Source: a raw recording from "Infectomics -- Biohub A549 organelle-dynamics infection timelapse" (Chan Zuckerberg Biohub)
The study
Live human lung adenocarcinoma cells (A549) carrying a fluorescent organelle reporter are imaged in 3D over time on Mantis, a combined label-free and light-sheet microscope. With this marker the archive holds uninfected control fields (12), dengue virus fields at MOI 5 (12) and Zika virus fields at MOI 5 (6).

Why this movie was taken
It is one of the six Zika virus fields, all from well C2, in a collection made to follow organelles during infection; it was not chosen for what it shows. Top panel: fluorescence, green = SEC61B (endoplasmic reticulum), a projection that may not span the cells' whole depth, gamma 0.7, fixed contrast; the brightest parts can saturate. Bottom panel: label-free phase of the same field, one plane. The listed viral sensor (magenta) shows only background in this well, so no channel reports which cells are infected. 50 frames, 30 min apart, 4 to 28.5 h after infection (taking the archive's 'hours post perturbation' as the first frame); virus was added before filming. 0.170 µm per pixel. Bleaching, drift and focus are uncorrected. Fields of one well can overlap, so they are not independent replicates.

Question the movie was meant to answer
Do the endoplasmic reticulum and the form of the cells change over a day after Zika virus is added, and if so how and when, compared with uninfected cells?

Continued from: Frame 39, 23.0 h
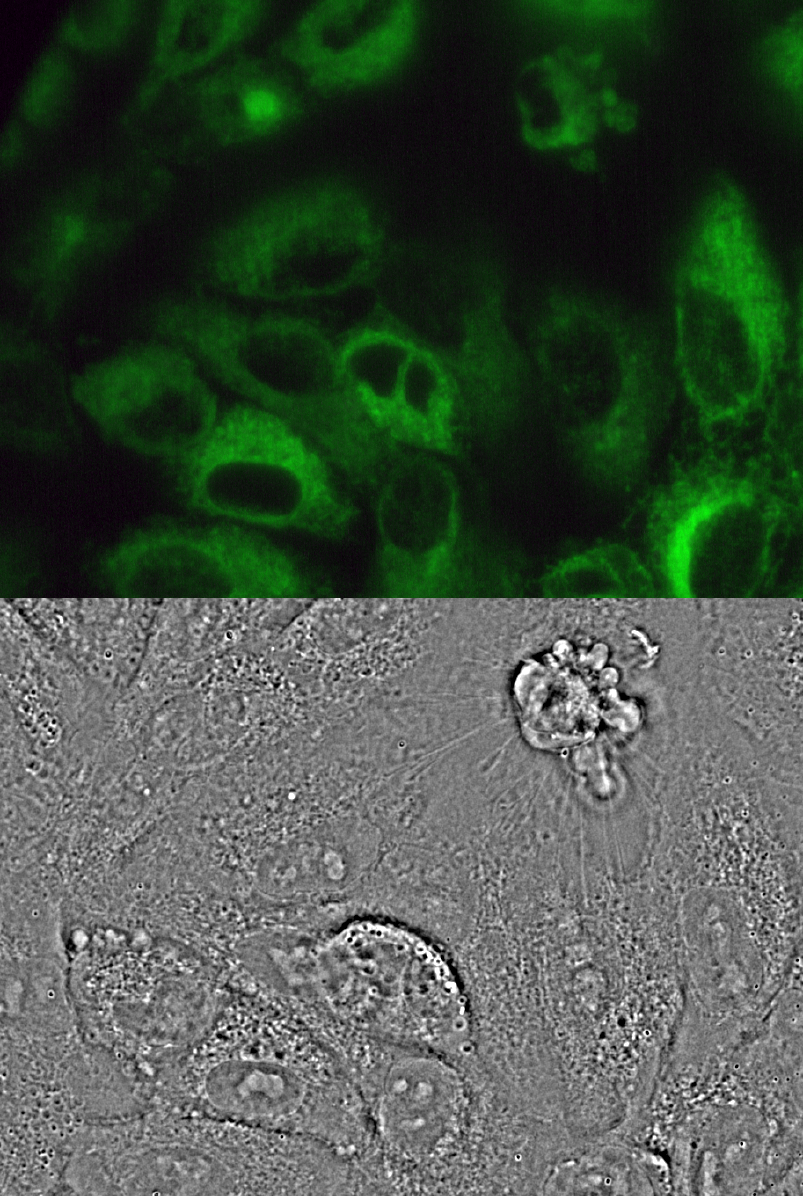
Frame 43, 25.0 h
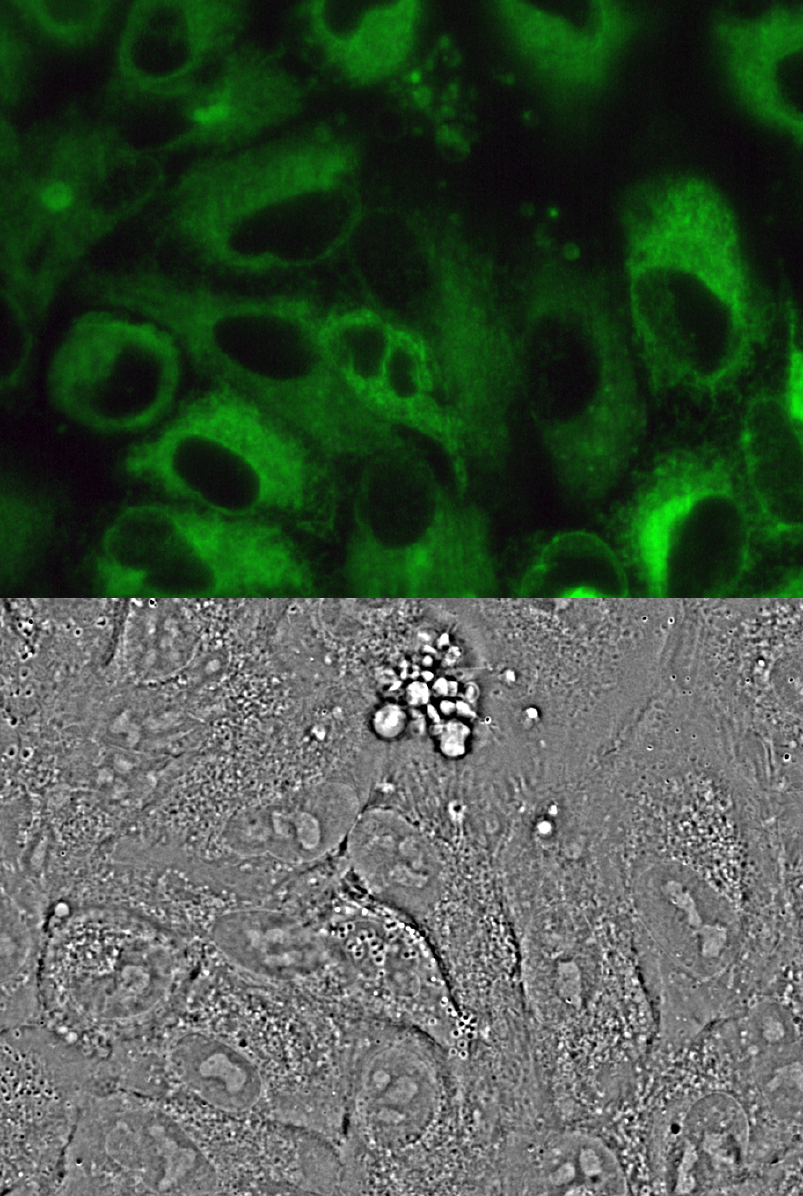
The dying cell near the top breaks up into membrane-bound fragments, which makes the apoptosis suspected at 23 h more likely. By 23.5 h its lobed body is a cluster of refractile spheres and its ER-poor space is gone. From 24 h a few SEC61B-bearing beads lie apart from it, and the radiating fibres fade. Blebs are probably pinching off with ER inside, but the trigger remains unknown.

A spread cell above the crescent-bearing daughter has polarised its ER without dividing in view. Its SEC61B was about equal at both ends of the nucleus at 20.5 h; by 24–25 h the tapered end holds about 2.5 times more, and the nucleus lies toward the other end. Migration polarity could do this, and so could viral ER concentration.

The perched cell is probably settling between its neighbours. By 24 h it extends a tapered, SEC61B-filled tail, and its refractile margin then weakens as it flattens. Its two spaces keep their partition. The formerly blebbing cell becomes rounder yet keeps its envelope and nucleoli, so this is not mitotic entry. The daughter's ER crescent persists, and both compact foci in the pair born at 14 h remain, the upper one narrower and elongated. Most cells show no new ER collapse at 25 h.

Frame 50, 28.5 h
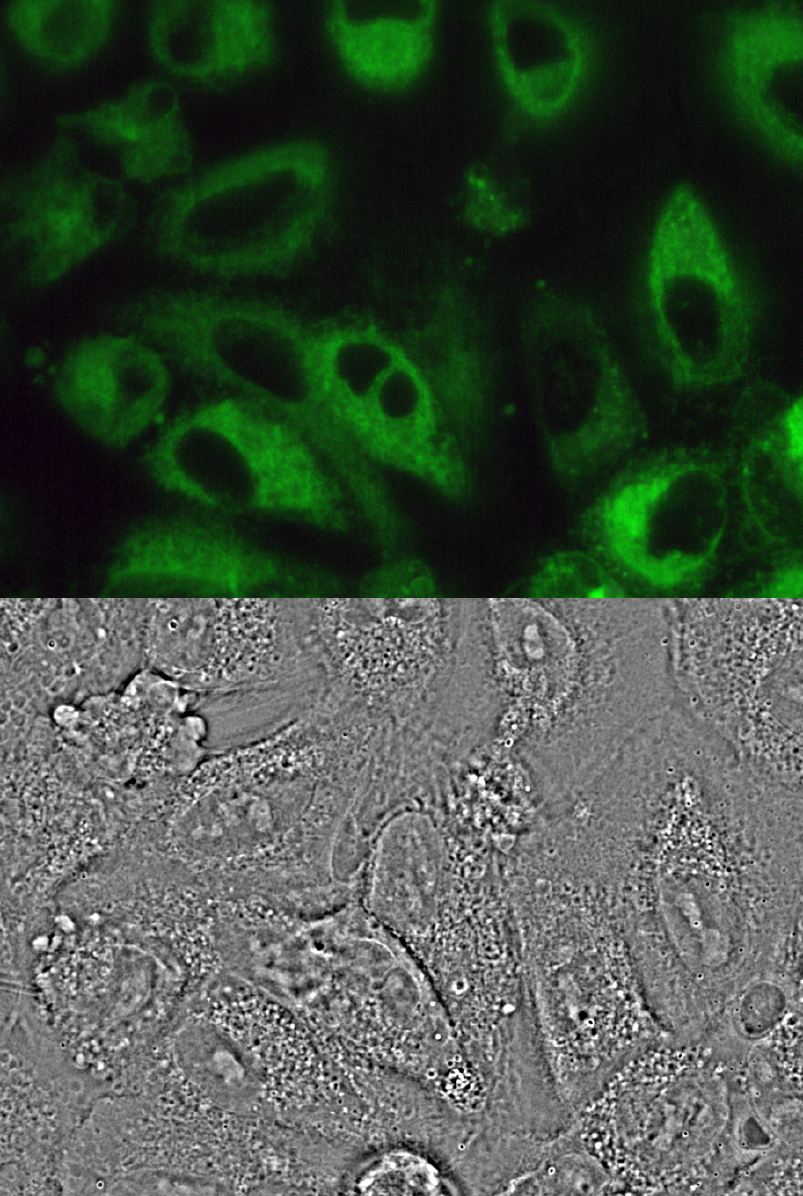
Cell death becomes more frequent at the end of the day, while ER organisation survives in most cells. The cell below the perched cell, which carried a compact juxtanuclear SEC61B focus at 19.5–21 h, is flat with nucleoli at 25 h; by 25.5 h it has collapsed into refractile, SEC61B-filled blebs, then fragments, much like the earlier dying cell, so apoptosis is likely. Between 28 and 28.5 h the upper daughter of the 14 h division, which held its own compact focus to 27.5 h, contracts, blebs and leaves retraction fibres. It is probably dying too, though blebbing in mitosis cannot be excluded from one frame. Its sister stays flat with its focus, so a focus does not by itself predict collapse.

The first dying cell's fragments shrink into a weakly refractile, granular cluster that retains some SEC61B, suggesting degradation or uptake by a neighbour.

The perched cell settles and spreads, its two spaces and partition intact, so they are stable compartments. The bright daughter's dense crescent and the neighbouring cell's one-sided ER both persist.

Late death fits Zika in other work, but stress from imaging or reporter is possible; only uninfected fields and an infection marker could decide.

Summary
The ER of these A549 cells is a continuous network, with SEC61B in the nuclear envelope, perinuclear membranes and peripheral lace. It is also where Zika would translate and copy its genome. It follows the cells as they crawl, divide and die. From 4 to 10 h, cells migrate with their ER intact, and one blebbing cell flattens by 10 h but blebs again from about 17 h. Between 11 and 15 h, three cells divide: each nuclear outline is lost or reduced, then SEC61B outlines new daughter nuclei within about an hour. Daughters of two divisions keep dense ER beside the nucleus: a crescent in one bright daughter to 28.5 h, and compact foci in the pair born at 14 h from about 15 h. Another cell's ER becomes one-sided by 23–24 h. A SEC61B-bearing fragmenting body enters at 20.5 h. Resident cells collapse by 23 h and 25.5 h, pushing ER into blebs and then fragments, probably by apoptosis; one daughter of the 14 h division probably follows at 28.5 h. A perched cell with two ER-free spaces settles and spreads from 24 h. Field-wide losses and returns of lace (7 h, 16.5–18 h, 22–24 h) are mainly focal; uninfected fields dim at the same times.

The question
Partly. Individual cells change: ER is rebuilt at mitosis (11–15 h), compact juxtanuclear ER appears from 12–15 h and is seen in more cells by 19–21 h, and blebbing collapse comes late (23, 25.5 and 28.5 h). Most cells stay spread, with intact envelopes and an extended ER. Two other Zika fields of this well also show fragmenting cells late (from about 24 and 26.5 h, and at 28.5 h). In three uninfected fields, I saw probable mitotic rounding but no fresh collapse of a flat cell into fragments, although one carries refractile debris. Dense one-sided ER is not specific: a bright uninfected pair of daughters shows it too. Late death therefore fits Zika, but the comparison rests on few events, one well per condition and fields that may overlap, and no channel marks infection. Changing focus prevents a reliable measure of gradual ER loss, so an effect of Zika is suggested for death and unproven for the ER.

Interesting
1. Compact or one-sided ER lies beside the nucleus in both daughters of two divisions, and the cell below the perched one has a similar focus before it collapses. The cell that collapsed at 23 h had a bright SEC61B patch in its nuclear notch at 18.5–19.5 h. In HeLa cells, Zika concentrates ER into perinuclear replication masses from about 16 h after infection [PMC10754076]. Persistence is well supported; the cause is not, because post-mitotic organisation and reporter load can look alike. Test with dsRNA and NS3 staining plus electron microscopy, in uninfected cells matched for reporter level and time since division.

2. The perched cell looks like debris early, yet holds organised ER and two lasting compartments, then spreads. It may be a binucleate cell or one with vacuoles, perhaps partly engulfed earlier. Late settling is fairly certain; its identity is not. Test with DNA and membrane dyes in full 3D stacks.

3. Similar warning signs end differently. The cell that blebs early can be followed throughout: it flattens by 10 h, contracts and blebs again from about 17 h, and is still alive at 28.5 h. The cell whose nucleus is scalloped at 9.5–10 h, and crossed by ER bands at 18.5–19 h, is the one that collapses at 23 h. Identity is clear; whether nuclear folding predicts death is a guess from one cell. Test by tracking with annexin V, a caspase reporter and an infection marker.

